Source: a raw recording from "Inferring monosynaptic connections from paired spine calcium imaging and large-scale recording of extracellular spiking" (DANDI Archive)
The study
Embryonic Wistar rat cortical neurons were cultured on microelectrode array chips of 26,400 electrodes. Calcium in dendrites and spines was imaged while about 1,000 electrodes recorded network spiking. The collection was made to ask whether the neuron driving a given spine can be identified by matching the spine's calcium signal to recorded spike trains.

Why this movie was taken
It is one of many such paired recordings (culture 3443), not chosen for what it shows, and may be uneventful. Activity is spontaneous; no stimulus or drug is recorded. One grey panel shows the whole field in a single spinning-disk confocal plane. The calcium indicator is not named; cell bodies, dendrites and spines brighten when their calcium rises. A faint regular background grid, if visible, is the chip's electrodes. Electrodes simultaneously recorded 128 sorted units, not necessarily the cells in view. Imaging was at 9.8 frames/s; each movie frame averages 3 raw frames (about 0.31 s), so fast changes are blurred. The 180 frames cover 0 to 54.92 s, an excerpt (raw frames 613-1152 of 1800). Pixels are binned 2x2, limiting spine detail; contrast is fixed, gamma 0.6, with no motion or bleaching correction stated. Scale is not recorded; the picture may be rotated or mirrored.

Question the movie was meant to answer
Does calcium signal change in the cell bodies and processes in view during spontaneous activity, and if so where, when, and together or separately?

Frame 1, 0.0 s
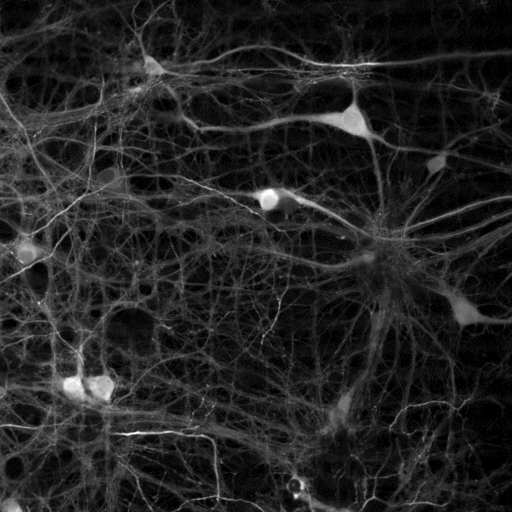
Rat cortical neurons have wired themselves into a dense network on the electrode chip. About a dozen indicator-bearing cell bodies lie among a mesh of dendrites and axons: a large multipolar neuron sends out thick, tapering dendrites, two bright neurons sit side by side, and many processes converge on a radial hub, probably a clump of cells partly out of the focal plane. The dark, rounded gaps that neurites skirt are probably cells carrying little indicator.

In cultures like this, synaptic excitation recruits neurons into spontaneous firing, often as network-wide bursts. Each spike opens voltage-gated calcium channels in the soma and dendrites, while glutamate acting on NMDA receptors can raise calcium in a single spine. Pumps and exchangers then clear it, typically over hundreds of milliseconds or more, so the indicator trails the spikes. The recording asks which compartments rise, and whether they rise together, as in a burst, or separately, as with local input.

For now, a baseline cannot be assigned. One of the paired neurons and the round cell near the hub are clearly brighter than the multipolar neuron, while the other paired neuron is only slightly so, but one frame cannot separate high calcium from high indicator content. Several thin processes outshine their neighbours, which could likewise be labelling or activity; only change over time will tell.

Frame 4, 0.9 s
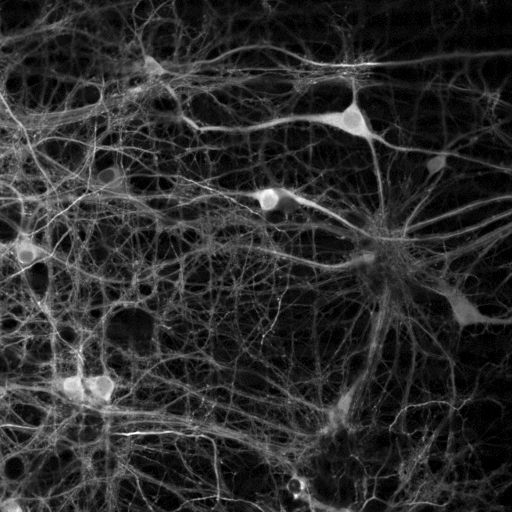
The network has just fired together, probably the onset of a spontaneous burst. From 0 to 0.6 s the cell bodies were still clearing calcium, the paired and left-edge neurons dimming by nearly a third and the mesh less, probably the tail of an earlier burst. Then, within one 0.3 s frame, calcium rose through much of the dendrite and axon mesh, most strongly on the side with the paired neurons, and in the multipolar neuron and its dendrites. Such simultaneity across separate cells fits spikes opening voltage-gated channels throughout these arbors better than input to single spines. The averaging hides who fired first.

In the multipolar and left-edge neurons and one of the pair, the cytoplasm now outshines the nucleus, which stands out as a dimmer disc. Calcium enters at the plasma membrane and probably has not yet spread through the nuclear interior; in hippocampal neurons the envelope itself adds no measurable delay [PMC1950097].

Participation is uneven but wide. The triangular neuron and the neuron beyond the hub rise by 13-15%, less than the left-edge neuron's near half, and only the small neuron above the hub barely changes. The thin, bright processes rise too, the one crossing toward the round cell by about 30%, so they carry burst calcium on top of a high indicator content.

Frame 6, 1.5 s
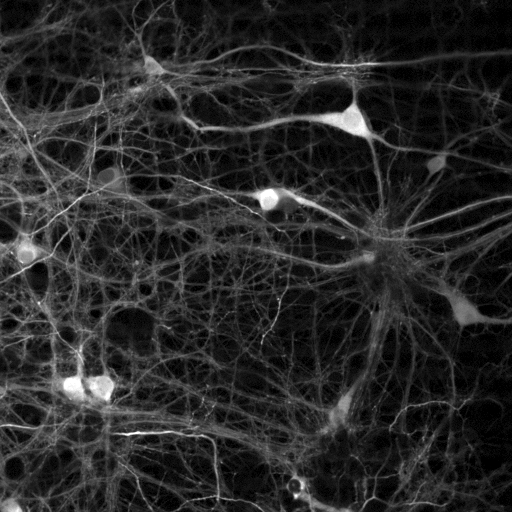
The burst peaks near 1.2 s and is already ending. Calcium climbed further in the dendrite and axon mesh, the paired neurons, the multipolar neuron and the left-edge neuron. By 1.5 s it had fallen in most of the mesh to below its 0.9 s level, while those cell bodies stayed bright. Thin processes have more membrane per volume, so pumps and exchangers probably clear them faster than somata. So quick a fall also suggests that most spiking had stopped.

Within the somata, nuclear calcium follows the cytoplasm more slowly. From 1.2 to 1.5 s the left-edge cytoplasm loses about 40% of its brightness but its nucleus only about 15%, so the two lose contrast; the multipolar neuron and one of the pair do the same more weakly. This fits calcium taking time to move between cytoplasm and nuclear interior.

The triangular neuron and the neuron beyond the hub join the burst, peaking at 1.2 s more than 40% above their pre-burst level; the small neuron above the hub rises by little more than a tenth. Thin, probably axonal processes, including the one crossing toward the round cell, also peak with the burst. They stand out at 1.5 s because they clear more slowly than the finest mesh, not because they escaped the burst.

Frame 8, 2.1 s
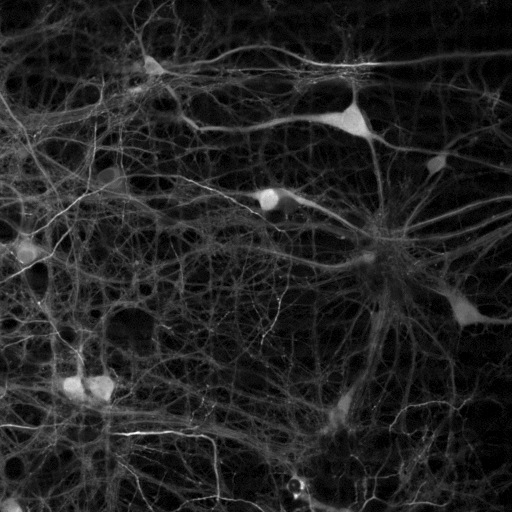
The network is recovering from the burst: calcium falls through both 1.8 and 2.1 s with no second rise, so pumps and exchangers are probably outpacing entry and any remaining spiking is too sparse to reverse the decline. The paired neurons, multipolar neuron and left-edge neuron, still bright at 1.5 s, now dim clearly along with the mesh. The round cell near the hub and its thick process dim too, so its brightness was partly calcium and it joined the burst.

The nuclei lag. In the left-edge and multipolar neurons nucleus and cytoplasm have evened out by 2.1 s, because the cytoplasm cleared faster; nuclear calcium probably has to spread back into the cytoplasm before it can be pumped out.

The triangular neuron and the neuron beyond the hub also fall back toward their pre-burst levels, confirming that they took part. The thin bright processes decline as well, from a peak at 1.2 s to nearly their starting level, so their standing brightness probably reflects high indicator content with burst calcium added on top.

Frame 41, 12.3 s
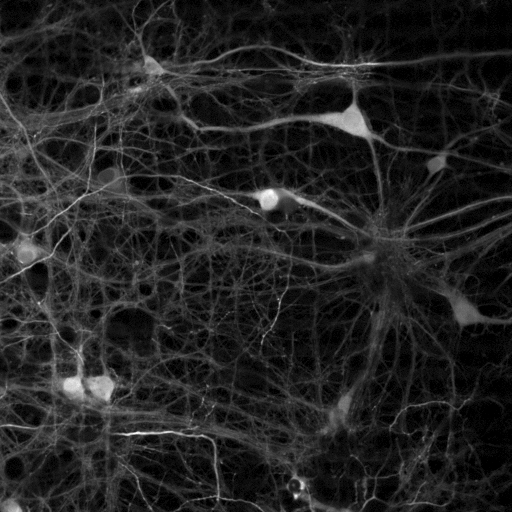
The network has fired several more bursts, peaking at 3.1, 4.9, 7.1, 9.2 and 11.7 s, and is again recovering, so the synchrony at the start was not a one-off. Calcium was still sinking from 10.1 to 11.0 s, the tail of the 9.2 s burst. By 11.4 s it had risen across the dendrite and axon mesh, and by 11.7 s it peaked with the paired, multipolar and left-edge neurons. By 12.3 s it was back near its 2.1 s level, showing no obvious lasting change.

The same neurons took part, which suggests stable recurrent wiring. Excitation probably reignites as synapses and excitability recover, then synaptic depression and calcium-activated potassium currents end each burst.

One neuron also fires apart. At 8.0 s, between bursts, calcium rose in the brighter of the paired neurons, its thick dendrite and thin branches while its partner kept falling.

The round cell and its thick process joined the burst, as did the neuron below the hub. At 11.4 s the fine dendrites near the pair had brightened more than the somata, and dim nuclei again lagged a bright cytoplasm. The triangular neuron and the neuron beyond the hub rose by roughly half, while the small neuron above the hub rose only about a tenth. The thin, bright axon-like processes rose with the burst and fell back.

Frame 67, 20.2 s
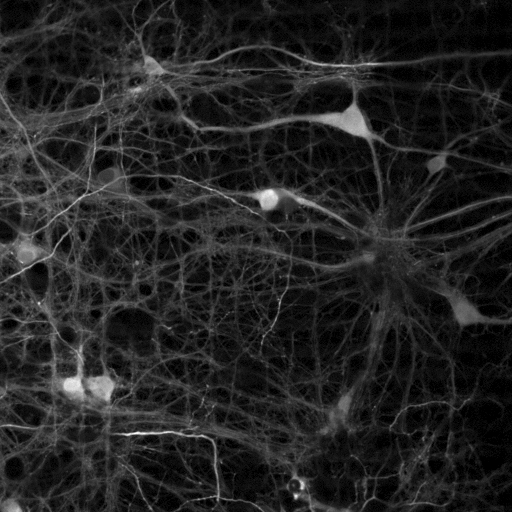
The network keeps cycling, with bursts peaking at 13.8, 16.0, 17.5 and 19.6 s, about every two seconds. Most cells were still losing calcium from 18.1 to 19.0 s. About 1 s of quiet may therefore be enough for synapses and excitability to recover before recurrent excitation reignites firing.

The brighter paired neuron moves first. At 19.0 s calcium rose in its soma, thick dendrite and thin branches, by about 40% in the branch arching past its partner, while the partner and the left-edge neuron kept falling and the mesh was flat; the shared rise followed one frame later. It had also risen alone at 12.9 s, about 0.6 s before the 13.8 s burst began, and just before the 17.5 s burst. It may be an early participant, or simply the first to recover.

Dendrites again lead the cell bodies. The mesh is already near its maximum at 19.3 s, while the paired and left-edge neurons brighten strongly up to 19.6 s, as expected if the larger cytoplasmic volume of somata fills more slowly. The left-edge nucleus is a dim disc inside bright cytoplasm at 19.6 s, and the contrast fades as the cytoplasm clears.

By 20.2 s calcium is close to its 12.3 s level, so clearance is keeping pace with repeated entry. The round cell and the neuron beyond the hub join again, while the small neuron above the hub barely responds.

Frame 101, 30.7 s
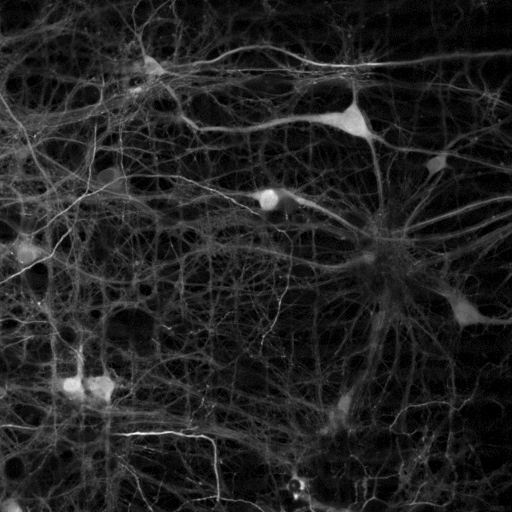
One neuron repeatedly fires apart from the network. At 28.8 s calcium rose in the brighter of the paired neurons, up its thick dendrite and along thin branches, including one skirting the large dark gap, while its partner and most of the mesh stayed low. A similar solo rise came at 22.7 s, and this cell also rose one frame ahead of the bursts that began at 25.5 and 27.3 s. A rise spanning soma and arbor fits a few spikes spreading back through the dendrites better than input to a single spine. By 29.1 s the 28.8 s event had faded, so it probably did not ignite the next burst directly.

That burst, the fifth of this stretch after peaks at 21.5, 23.3, 25.5 and 27.6 s, began by 29.5 s and recruited the usual neurons, which suggests stable wiring. Mesh and somata kept rising together to 29.8 s, so the dendrites' lead is less clear here. The left-edge nucleus again lagged its cytoplasm, then outlasted it.

At 30.7 s calcium is close to its 20.2 s level, another sign that each load is cleared. The small neuron above the hub responds weakly, by about a tenth.

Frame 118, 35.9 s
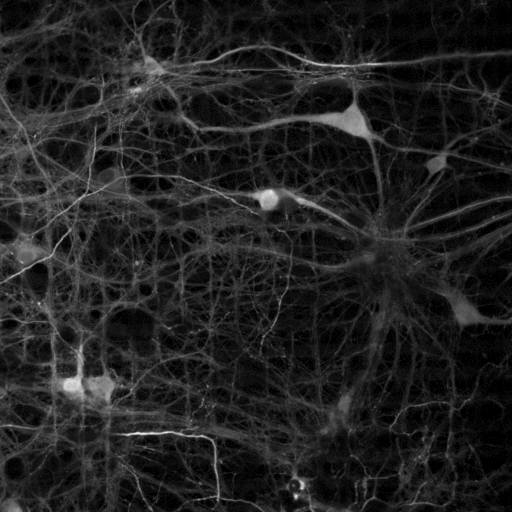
The brighter of the paired neurons has again fired apart from the network, about 1.2 s after another burst. At 35.6 s calcium rose in its soma and thick dendrite, and thin branches skirting the large dark gap and running past its partner stood out, while the partner, the left-edge neuron and most of the mesh kept falling or stayed flat. These are probably the same cell's branches, filled by a few spikes. The cell also stayed high at 32.5-32.8 s, just after a weak burst at 32.2 s, while its partner and the mesh cleared, as if it kept firing. This suggests it is more excitable or gets stronger input between bursts; whether it helps start the next one remains open.

The 34.4 s burst itself was abrupt: calcium had barely risen at 34.1 s, peaked at 34.4 s across mesh and somata together, and fell sharply in the mesh by 34.7 s. The left-edge nucleus again started as a dim disc. The usual neurons joined, and the small neuron above the hub changed little. By 35.9 s the partner and multipolar somata sit about 30% below their 30.7 s levels, probably because recovery is further along, while the mesh is nearly the same.

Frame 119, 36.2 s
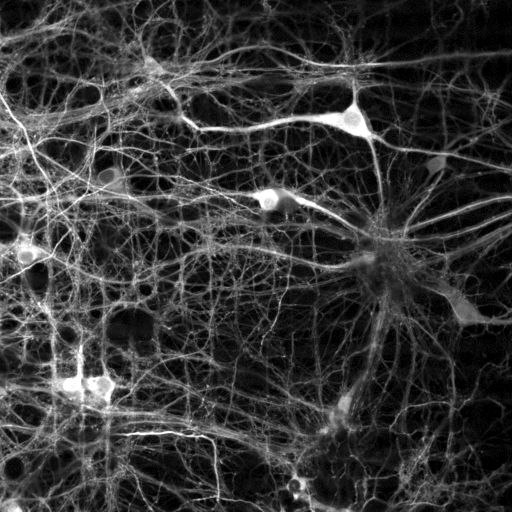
The network has reignited about 1.8 s after the 34.4 s peak, in keeping with the roughly two-second cycle. Between two frames, calcium jumped through the dendrite and axon mesh and in the paired, multipolar, round and left-edge neurons, so recurrent excitation recruited them faster than this averaging can order. The brighter paired neuron fired alone about 0.6 s earlier; it may be more excitable as the network recovers, but the gap is too long to show that it triggered the burst.

Nuclei again trail. In the left-edge and multipolar neurons they are dimmer discs inside bright cytoplasm, and a faint neuron between the left-edge and round cells shows the same pattern, so it joined. The triangular neuron and the neuron beyond the hub also rise by more than half; the small neuron above the hub rises by less than a tenth, little more than its surroundings.

The thin axon-like process crossing toward the round cell nearly doubles in brightness with the mesh. It therefore takes part in the burst, although the sudden rise of everything around it makes it stand out less.

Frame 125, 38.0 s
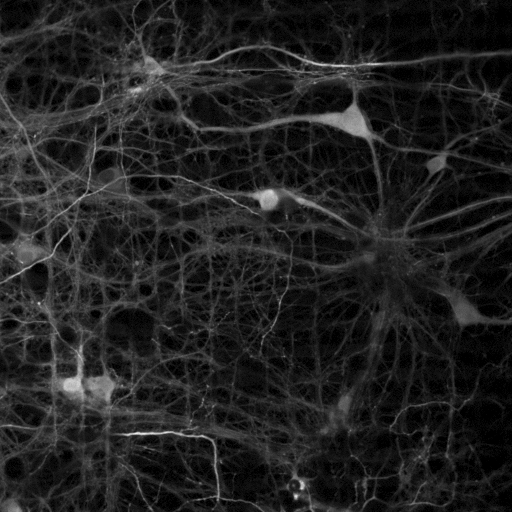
The network is clearing the 36.2 s burst and has not reignited by 38.0 s, so this pause already matches the preceding 1.8 s interval. Calcium falls steeply in the dendrite and axon mesh until about 36.8 s, then levels off by 37.4 s, as expected when pumps and exchangers remove most of the load and entry stays low. Somata clear more slowly: the brighter paired neuron and the round cell still stand out. Their nuclei probably hold the residue, and the multipolar and left-edge nuclei lose their dim-disc contrast.

The small neuron above the hub simply returns to its resting level after a weak rise, with no firing of its own that can be told from noise.

The thin process crossing toward the round cell fades too, but after the peak it holds a larger share of its rise than the mesh does, so it stands out while its surroundings darken. Slower clearance in a somewhat thicker, well-labelled process is enough to explain this. The brighter paired neuron shows no clear solo event this time, so such firing does not follow every burst within this window.

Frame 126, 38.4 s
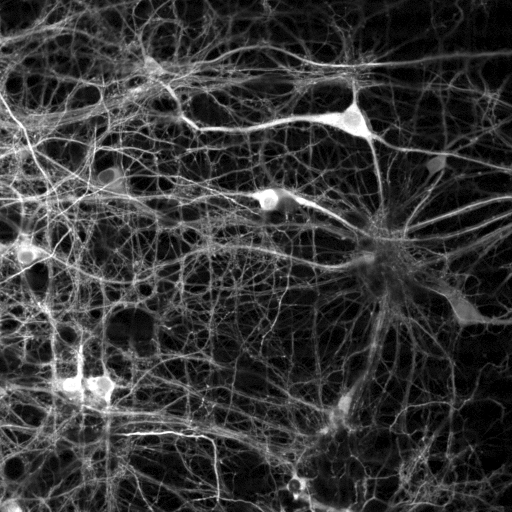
The network has fired its next burst about 2.2 s after the last, so the cycle is only roughly regular. Within one frame, calcium rose steeply through the dendrite and axon mesh and in the paired, multipolar, round and left-edge neurons, again too fast to order. The brighter paired neuron showed no clear solo event beforehand, so bursts do not seem to need one; recurrent excitation probably ignites once synapses and excitability recover.

Fresh calcium is again filling cytoplasm first: the multipolar and left-edge nuclei, and that of the second paired neuron, reappear as dimmer discs.

The thin process crossing toward the round cell almost doubles in brightness, the fine branch below that cell rises by about 80%, and the long process arching above the multipolar neuron rises slightly from its bright resting level. Even the small neuron above the hub rises a little. No labelled element visibly falls as the burst begins, so this looks like excitation reaching the whole network in view, to differing degrees.

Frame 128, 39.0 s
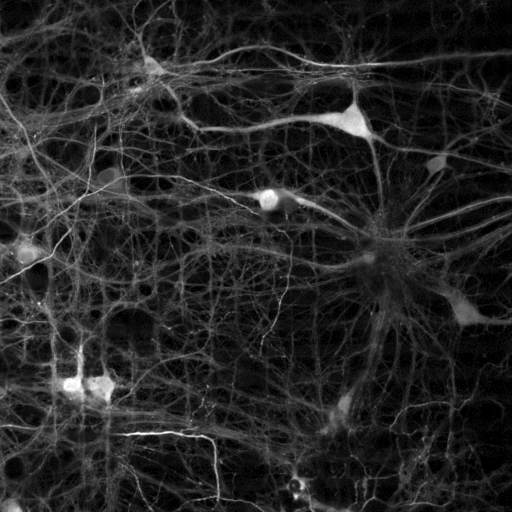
The network has ended the 38.4 s burst and is clearing its calcium, with somata lagging the mesh as before. Dendrites and axons already dim steeply by 38.7 s, the mesh by about a third, and continue down at 39.0 s, while the paired, multipolar and round cells stay at or near their peak at 38.7 s before fading. Nuclear calcium also trails: the left-edge nucleus goes from a dim disc to slightly brighter than its surroundings by 39.0 s, and the multipolar nucleus moves closer to its cytoplasm.

The brighter paired neuron clears unusually slowly, and its thick dendrite and thin branches stay above the surrounding mesh at 39.0 s, as a few trailing spikes would produce.

The thin process crossing toward the round cell and the fine branch below that cell fall along with everything else, but more slowly than the mesh. That slower decline makes them appear brighter and more continuous against a darkening background, and needs no separate firing.

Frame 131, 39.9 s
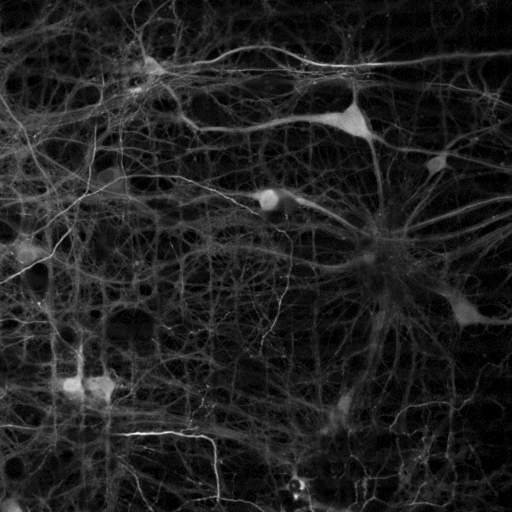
The network stays quiet for about 1.5 s after the 38.4 s burst, and its neurons keep exporting calcium without visible re-ignition. The paired neurons, the left-edge neuron and the round cell carry most of the remaining decline. The mesh falls more gently, as expected if its thin processes had already cleared most of their load by 39.0 s. The left-edge nucleus fades with its cytoplasm but remains slightly brighter, again consistent with slow exchange between the two.

A branch arching away from the paired neurons stands out until 39.3 s, then sinks toward the mesh by 39.9 s. The brighter paired neuron's soma and thick dendrite also hold up until 39.3 s, so the branch probably belongs to that cell, and its late decay suggests a few trailing spikes.

The process crossing toward the round cell drifts down to about its resting level, and the small neuron above the hub stays flat. Neither shows activity of its own in this pause.

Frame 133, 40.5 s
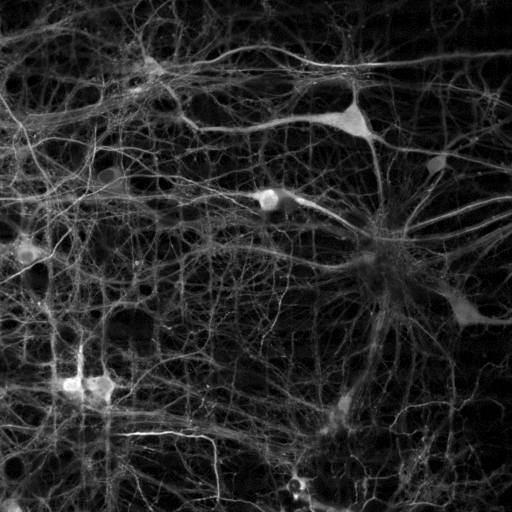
The brighter paired neuron has fired just ahead of the network. At 40.2 s calcium rose in its soma, thick dendrite and thin branches, one skirting the large dark gap and one arching past its partner, while the partner and most of the mesh stayed low. By 40.5 s the burst had recruited the mesh and the paired, left-edge and round cells, about 2.1 s after the last. A lead of roughly 0.3 s, like the one seen at 19.0 s, makes this neuron a plausible early participant, perhaps because it is more excitable or better driven as the network recovers. It cannot be called the trigger, since the 38.4 s burst had no clear solo event before it and unseen cells could drive both.

The arching branch lit with this neuron, so it probably belongs to it rather than to its partner.

The left-edge nucleus is again a dim disc in fresh cytoplasmic calcium. The process crossing toward the round cell and the fine branch below it both brighten by nearly a fifth as the burst begins, so they take part as well.

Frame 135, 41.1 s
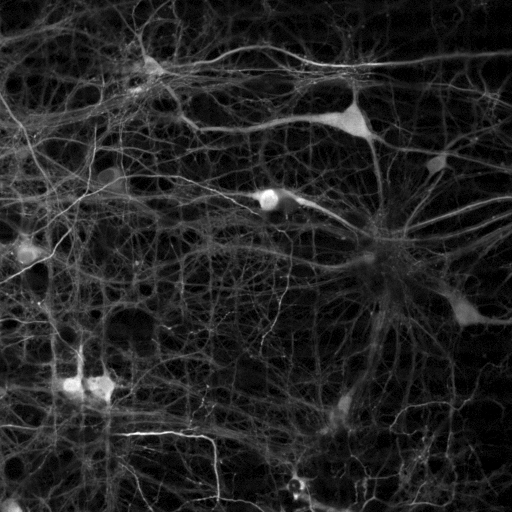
The network's burst has crested and is already ending. Between 40.5 and 40.8 s the mesh rose only a little further, while the slower somata gained much more: the second paired neuron and the left-edge neuron brightened by half or more and the round cell by about a third. Calcium then fell sharply in dendrites and axons by 41.1 s while these somata stayed bright. Such a fall suggests that most spiking stopped within a few hundred milliseconds, probably through synaptic depression and calcium-activated potassium currents. The peak is smaller than at 38.4 s, the mesh reaching well under half that rise, so the network recruited more weakly this time.

Calcium again reaches the nuclei late. The left-edge nucleus and that of the second paired neuron are still dimmer discs at 40.8 s, but by 41.1 s the first is at least as bright as its fading cytoplasm and the second has nearly evened out.

The process crossing toward the round cell and the fine branch below that cell peak at 40.8 s and fall by 41.1 s. They drop less steeply than the mesh, which is why they look continuous as it darkens.

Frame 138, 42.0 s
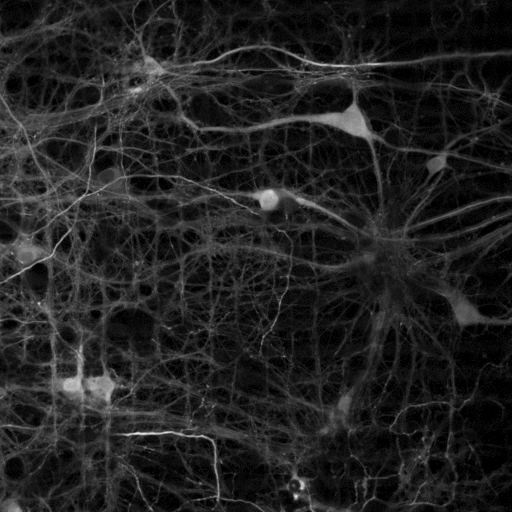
The network is in the quiet phase after the 40.8 s burst, and its neurons are clearing calcium with no visible re-ignition by 42.0 s, still short of the roughly two-second cycle. Somata now carry most of the decline: the paired neurons, the round cell and its thick process, and the left-edge neuron dim step by step. The dendrite and axon mesh sinks more gently, having lost most of its load by 41.1 s.

In the paired neuron with the thick dendrite, a rounded region, probably the nucleus, outshines the surrounding cytoplasm. The left-edge nucleus also remains distinguishable as its cell fades. Both fit slow clearance of nuclear calcium. That neuron's thick dendrite and thin branches brighten slightly at 42.0 s while its soma still falls, too small a change to call a solo event.

The process crossing toward the round cell and the fine branch below that cell had, like the mesh, already shed most of their burst calcium by 41.1 s, so they change little while the slower somata fade. Their steady brightness is best read as a well-labelled resting level, not continued firing.

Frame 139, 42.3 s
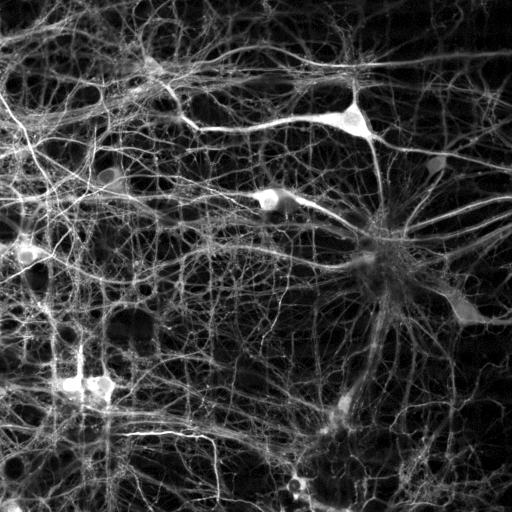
The network has reignited about 1.8 s after the 40.5 s onset, keeping the loose two-second cycle. Within one frame calcium jumped through the dendrite and axon mesh and in the paired, multipolar, round and left-edge neurons, too fast to order, and this is the strongest burst so far, following one of the weaker ones. The brighter paired neuron showed at most a slight dendritic rise beforehand, again suggesting that recovered synapses and excitability can restart bursts without a clear solo event.

Fresh calcium fills cytoplasm first: the left-edge, multipolar and faint neurons' nuclei stand out as dimmer discs. A long process sweeping from the left-edge neuron toward the hub also lights up with its soma, so it is probably that cell's dendrite.

The rise extends to every bright element in view. The process crossing toward the round cell doubles, the fine branch below that cell nearly does, and the triangular neuron and the neuron beyond the hub rise by more than half. The long arching process above the multipolar neuron and the small neuron above the hub gain only about a tenth or less, so they are either weakly recruited or poor reporters.

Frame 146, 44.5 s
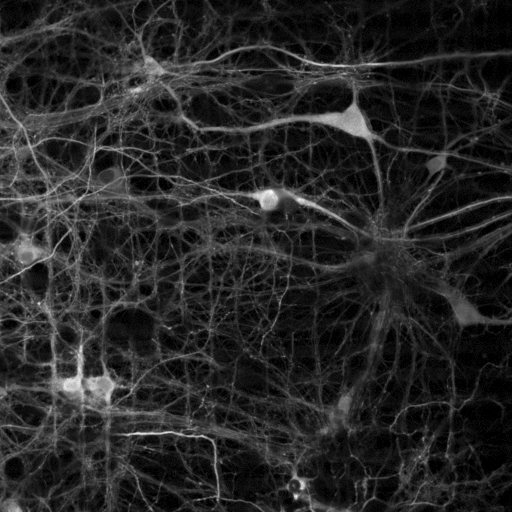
The network has cleared the 42.3 s burst and is re-igniting by 44.5 s, about 2.2 s after the last onset. Calcium falls steeply in the mesh by 43.0 s and more slowly to a low near 43.9-44.2 s. The paired neurons and round cell stay brighter for longer, as before.

The new rise is still partial. The mesh, the left-edge neuron, both paired neurons and the round cell with its thick process brighten within one frame but stay well below their 42.3 s levels, so this frame either averages the first moments of recruitment or shows a weaker burst. The arching branch and the one skirting the large dark gap light up too, but the brighter paired neuron shows no earlier solo rise. The left-edge nucleus is again dimmer than its freshly filled rim.

The small neuron above the hub keeps declining to about 44.2 s along with its neighbours. The process crossing toward the round cell rises by about a fifth with the onset.

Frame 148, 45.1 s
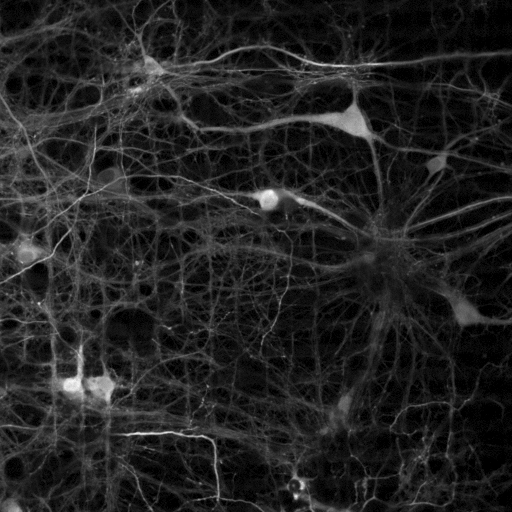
The network's burst has peaked and is already ending, and it was a weak one. After the partial rise at 44.5 s the mesh gained only a little more by 44.8 s, reaching roughly a fifth of its 42.3 s rise, and the multipolar neuron brightened far less than before. The paired neurons, the round cell with its thick process and the left-edge neuron did climb further, as slower somata do. By 45.1 s calcium had fallen sharply in dendrites and axons while the paired and round somata stayed bright, so most spiking probably stopped within a few hundred milliseconds. Coming after the strongest burst of the recording, the weak response may reflect synapses or excitability that had not fully recovered, though this is a guess.

Nuclear calcium again lags. At 44.8 s the left-edge nucleus and that of the second paired neuron are dimmer discs, and by 45.1 s both have about evened out with their falling cytoplasm.

The process crossing toward the round cell and the fine branch below that cell peak at 44.8 s and decline with the mesh by 45.1 s.

